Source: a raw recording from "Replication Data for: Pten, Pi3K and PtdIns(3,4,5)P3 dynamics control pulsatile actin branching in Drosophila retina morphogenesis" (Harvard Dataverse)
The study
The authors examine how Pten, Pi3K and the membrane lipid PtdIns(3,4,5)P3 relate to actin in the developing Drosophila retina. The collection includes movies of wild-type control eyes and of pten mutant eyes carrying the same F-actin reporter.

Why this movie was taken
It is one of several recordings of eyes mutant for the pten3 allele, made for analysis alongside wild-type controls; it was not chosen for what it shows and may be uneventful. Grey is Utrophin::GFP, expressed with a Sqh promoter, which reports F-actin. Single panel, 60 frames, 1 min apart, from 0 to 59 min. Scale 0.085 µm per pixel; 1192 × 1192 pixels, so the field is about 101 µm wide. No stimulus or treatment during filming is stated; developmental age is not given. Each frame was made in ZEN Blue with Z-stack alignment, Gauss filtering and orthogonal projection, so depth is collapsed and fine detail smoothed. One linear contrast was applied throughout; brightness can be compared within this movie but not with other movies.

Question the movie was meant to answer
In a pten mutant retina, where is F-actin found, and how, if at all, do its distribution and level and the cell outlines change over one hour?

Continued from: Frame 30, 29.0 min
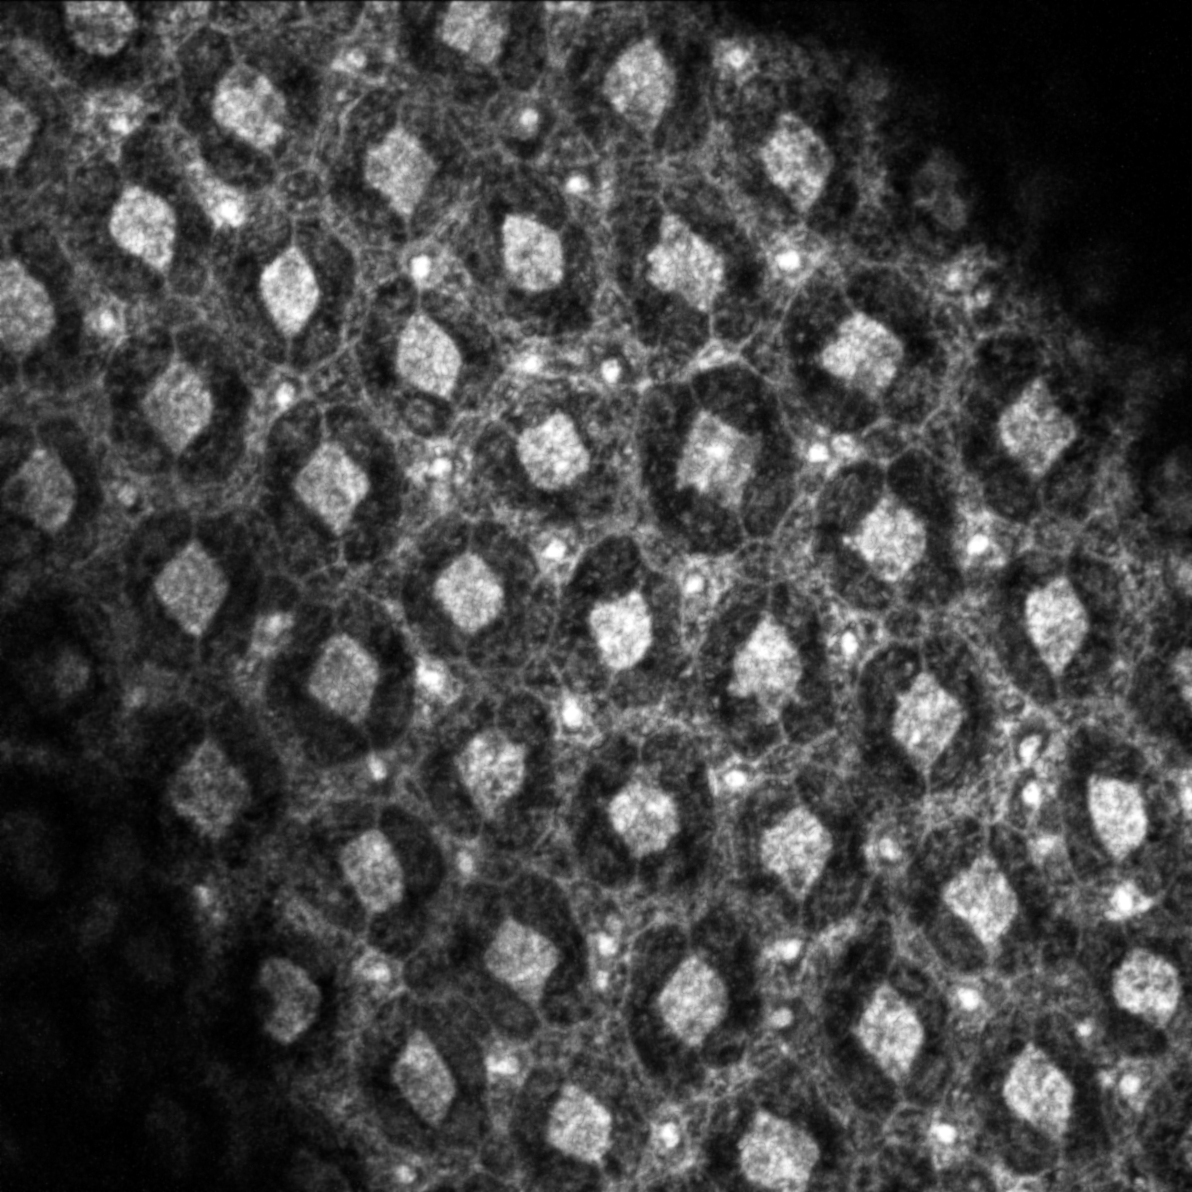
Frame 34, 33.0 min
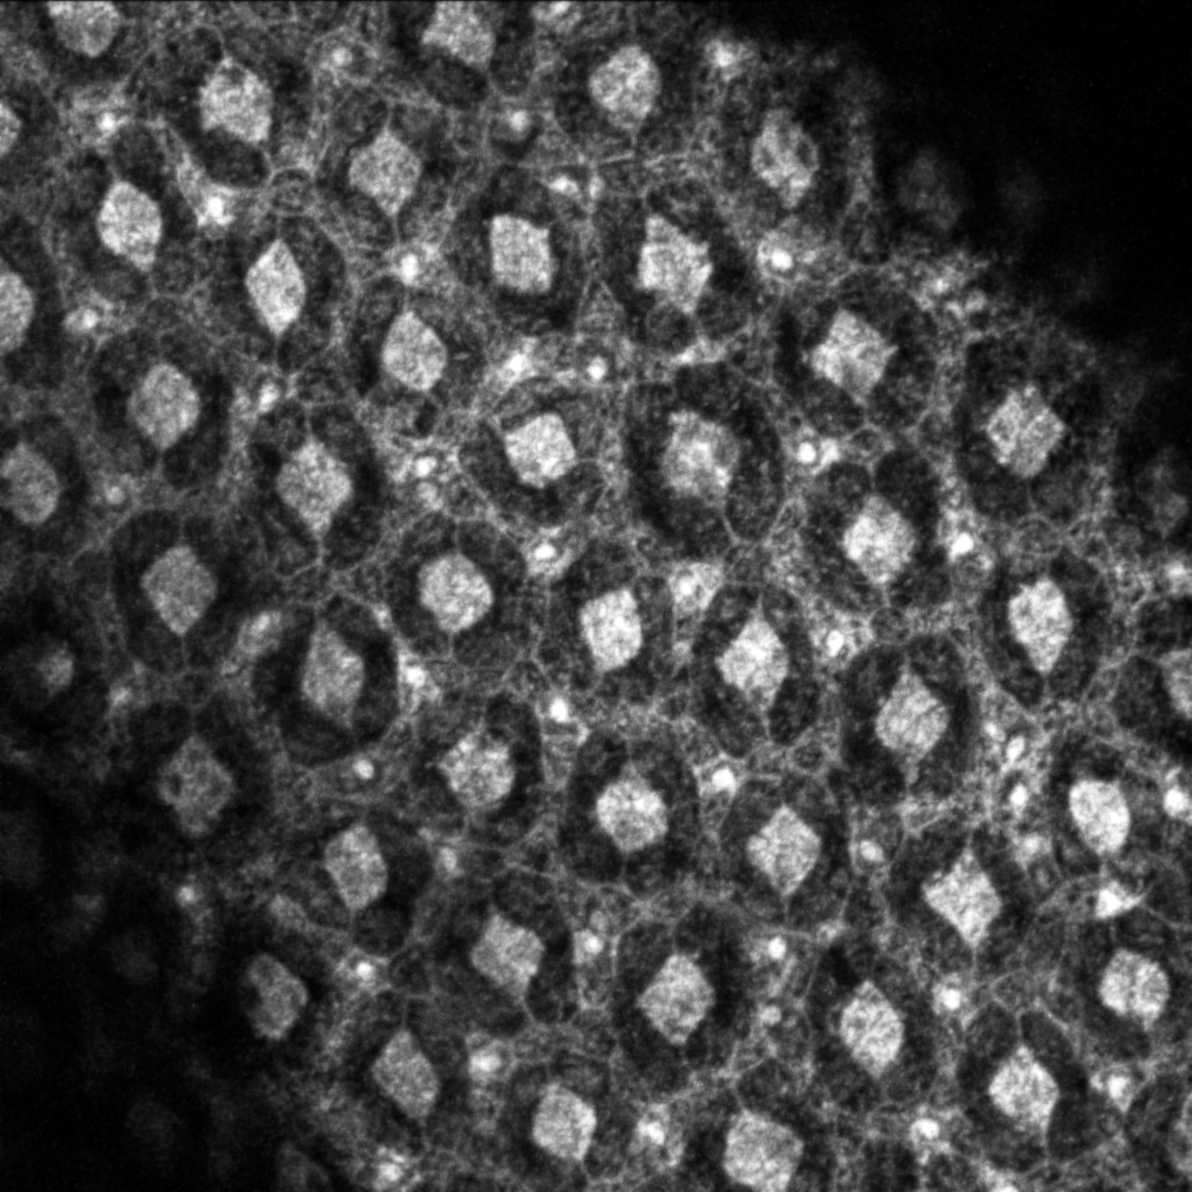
Primary pigment cells keep different apical F-actin levels, and single cells change level alone. Below the large ommatidium, the primary region that had rounded and lost F-actin regains mesh by 33 min. In the unit left of the large one, the upper right primary stays meshy while its lower left partner is clearly poorer. In the unit below and to the right, the primaries stay at a steady low level while the ragged cone group sharpens at both poles. Probably cortical assembly varies cell by cell, so low F-actin in primaries is not a fixed state. In other work, primaries carry a sparse, patchy medial meshwork before about 30 h after puparium formation [PMC12848579].

The probable bristle group between these units and the large one keeps its regrown broad F-actin patch, slightly brighter by 31 to 33 min. The small triangle on the large ommatidium's upper border thins to a strand, so it was transient. Farther to the lower right, a gap around another probable bristle core closes by 32 min, and a cone group becomes concave-sided as its left corner projects. Cell arrangement holds.

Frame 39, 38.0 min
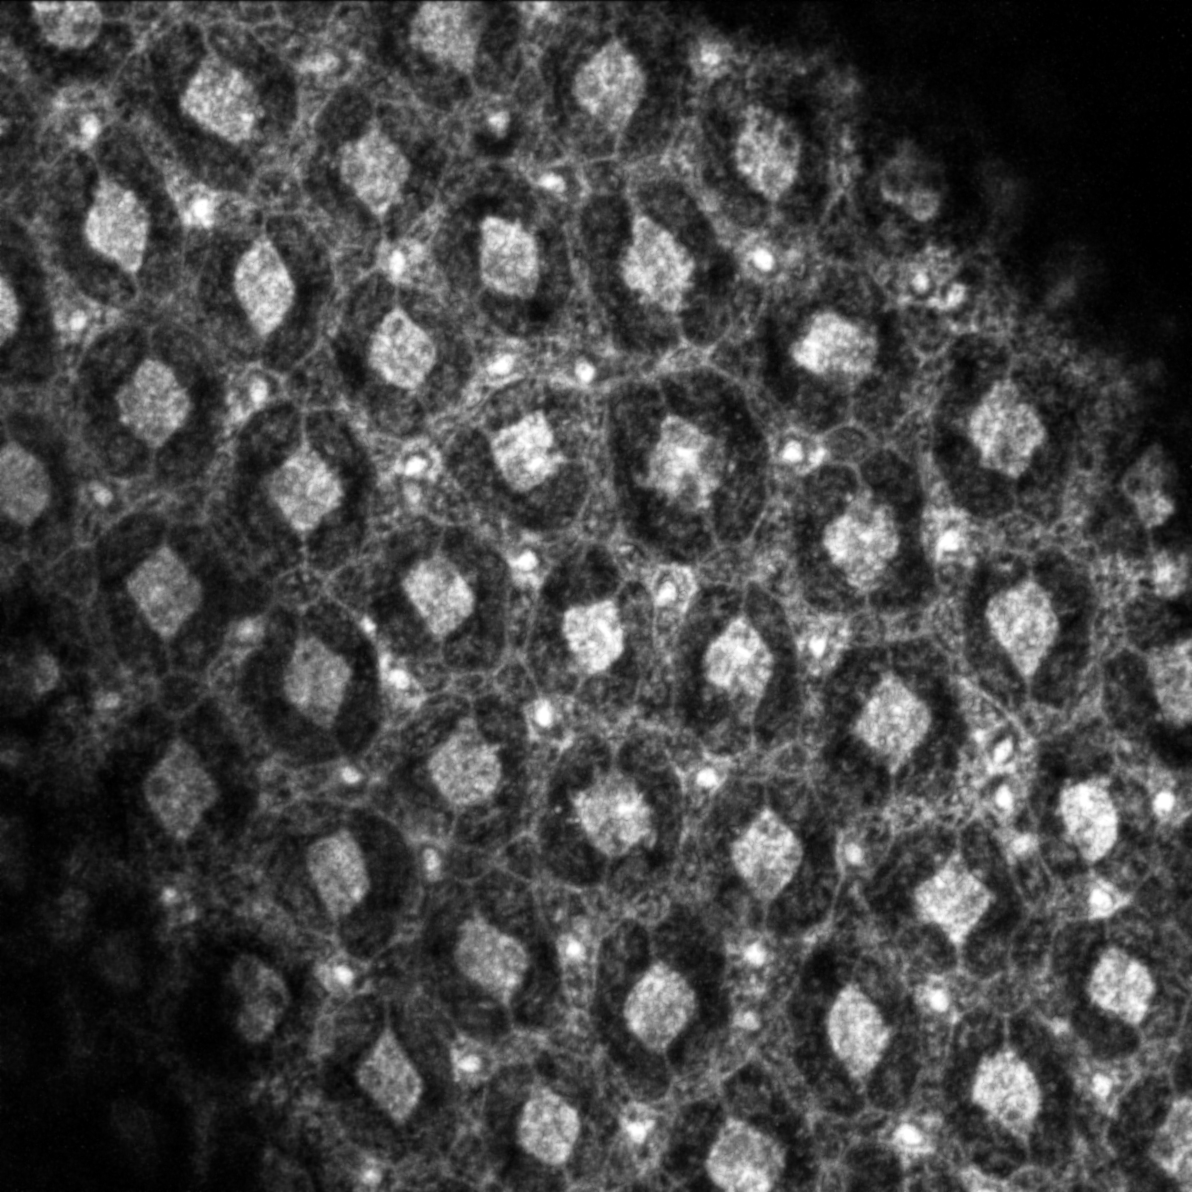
Cone cells in several ommatidia now lose their smooth borders with the primaries, while nearby contacts tighten into sharp corners. The large ommatidium's cone group stays ragged around a bright off-centre F-actin focus, and its left neighbour goes from a compact square at 33 min to a notched outline with a right-hand projection by 38 min. Two rows below, an oval cone group broadens sideways from 36 min, gaining an irregular edge and a brighter internal focus. Small actin protrusions or local tugs at adhesions could both roughen these borders. To its lower right, by contrast, a skewed group becomes a straighter-sided, more symmetrical diamond, and above the large unit's right side a diamond flattens into a broad block. Such mixed outcomes again favour local control.

The probable bristle group below the large unit opens up from within: by 37 to 38 min a rim surrounds a bright core across an F-actin-poor gap, while the patch as a whole stays about as large and nearly as bright. Its actin is thus mostly rearranged rather than lost, probably as the surrounding apices contract and relax. Cell arrangement holds.

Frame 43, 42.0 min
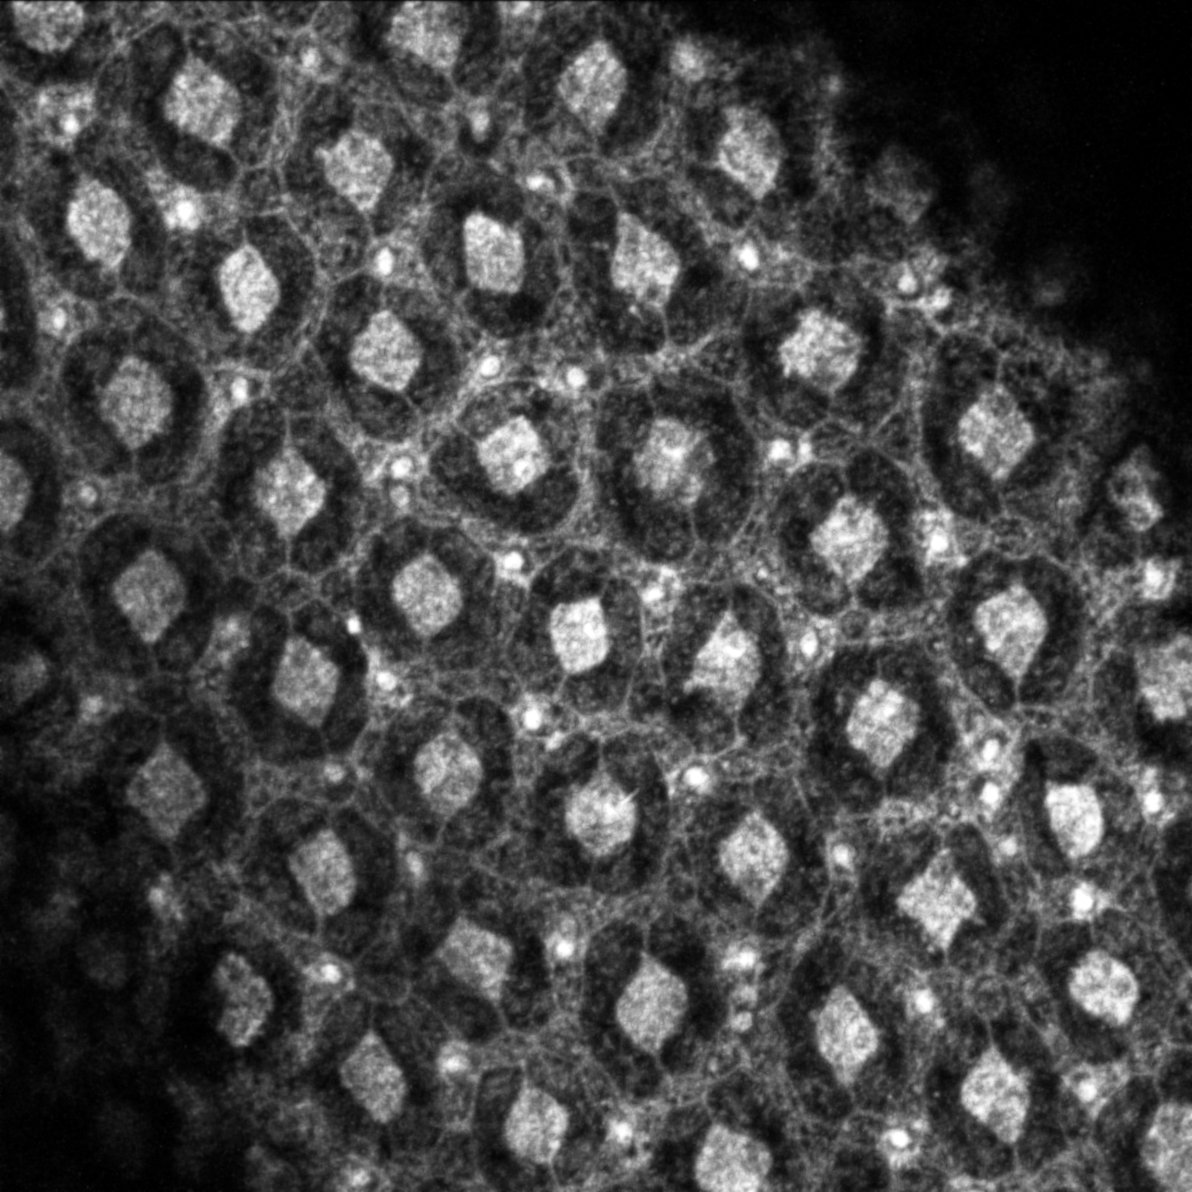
The two primary pigment cells of one ommatidium hold different amounts of cortical F-actin. In the unit just left of the large one, the upper right primary stays filled with mesh through 42 min, while its lower left partner loses about a tenth of its already low signal and forms a smooth, F-actin-poor crescent. The junction between the partners marks this boundary, so the meshwork is probably regulated by each cell and not by the whole ring. The lattice to the upper left is drawn into fine, nearly parallel strands, but the unit's outline widens only within its usual fluctuation. The enclosed cone group loses its notch and projection, becoming a compact block.

Cone-primary contacts elsewhere still act separately. Farther up and left, a narrow diamond blunts by 42 min, while its upper right neighbour extends a side corner. Below the large unit, one group becomes lopsided as its lower left corner projects; the formerly broadened oval below it compacts, with a thin F-actin streak reaching from its internal focus toward a primary by 41 to 42 min, perhaps a small protrusion or bundle. The gap around the bristle core below the large unit has closed again. Cell arrangement holds.

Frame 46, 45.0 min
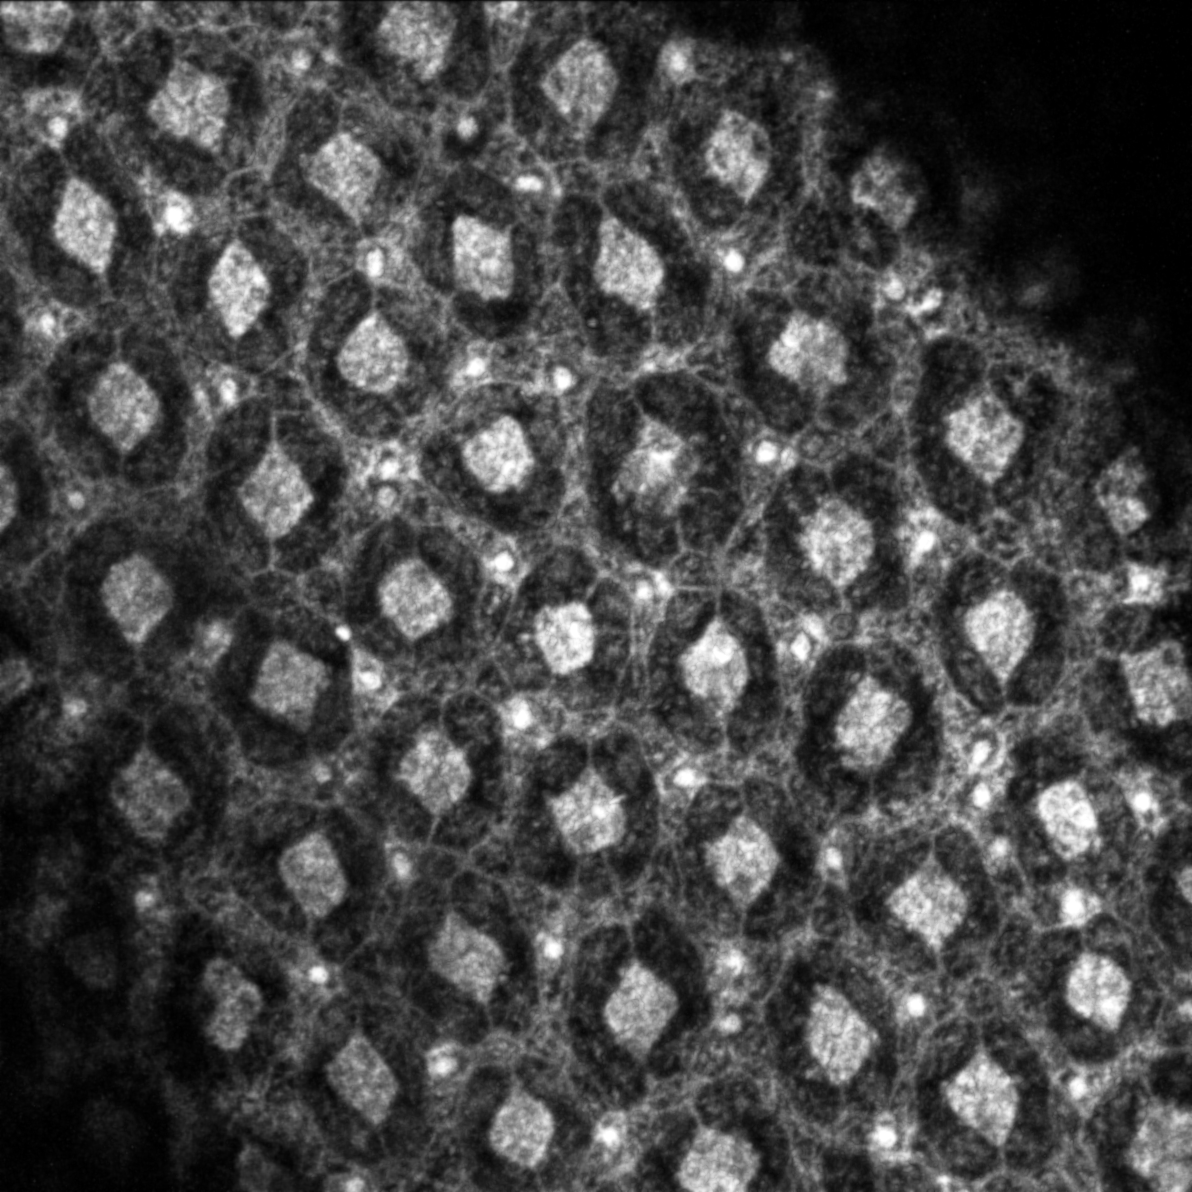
The unequal primary pair left of the large ommatidium persists: mesh still fills the upper right cell and the lower left cell stays F-actin-poor at 45 min, so the difference lasts many minutes. The large unit's primaries also remain F-actin-poor at an unchanged level. Cortical assembly therefore seems to be set cell by cell, with slower turnover of state than the corner changes. The large unit's ragged cone group draws toward its upper pole into a lopsided wedge, retaining its bright focus.

Below it, the lopsided cone group retracts its lower left corner and becomes a nearly symmetrical diamond by 44 to 45 min, while farther down to the right a concave-sided group fills out. The thin streak reaching toward a primary is still present at 43 min and again, shorter, at 45 min, so it outlasts most corner changes and may be an actin bundle running out from the internal focus.

In the lattice, an F-actin-poor gap opens between the core and a diamond-shaped rim at the probable bristle group to the right of the newly symmetrical cone group, another local clearing. Cell arrangement holds.

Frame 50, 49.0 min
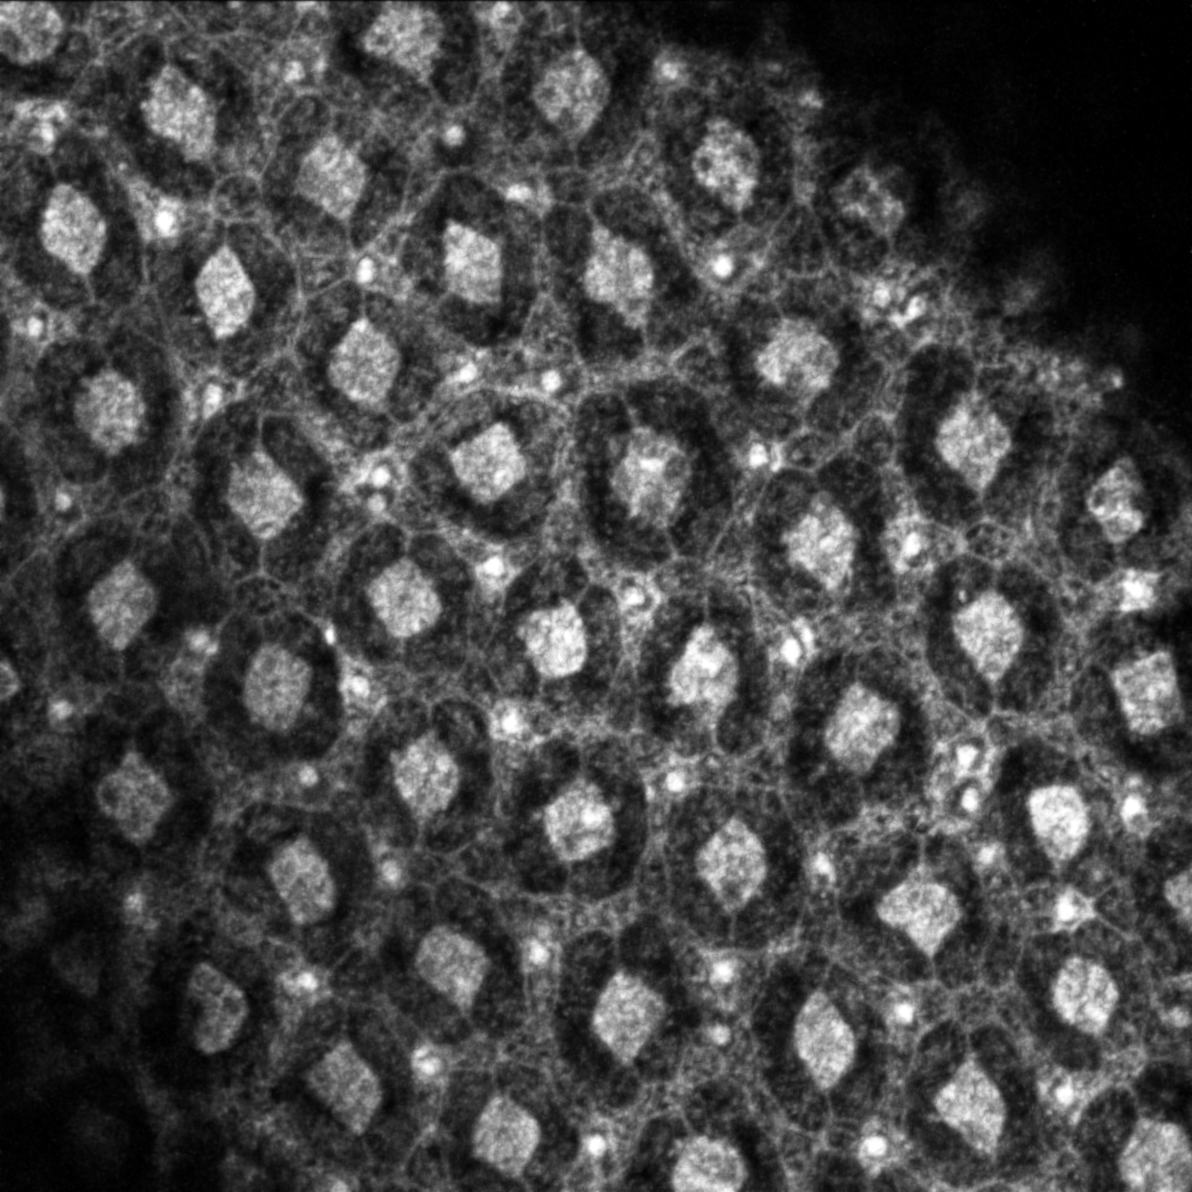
Cone-primary contacts keep pulling and relaxing separately, now with a clear handover between corners of one cone group. Low in the right half of the eye, this group shortens its pointed upper pole into a broad diamond by 48 min, then becomes a blunt-topped wedge with its left corner projecting at 49 min, probably as junctional tension shifts. Its upper right neighbour changes from an oval to a teardrop with a pointed lower pole. The large ommatidium's cone group rounds up from its wedge but retains its F-actin focus.

The primaries around the cone group to the wedge's upper left widen into a rounder ring by 47 to 49 min, another local apical expansion.

Lattice clearing also moves between sites. The diamond-shaped gap noted at 45 min closes by 47 min, while F-actin-poor spaces open around a pair of bristle cores farther right. The site below the large unit reopens its gap by 49 min, supporting recurrent local remodelling. Cell arrangement holds.

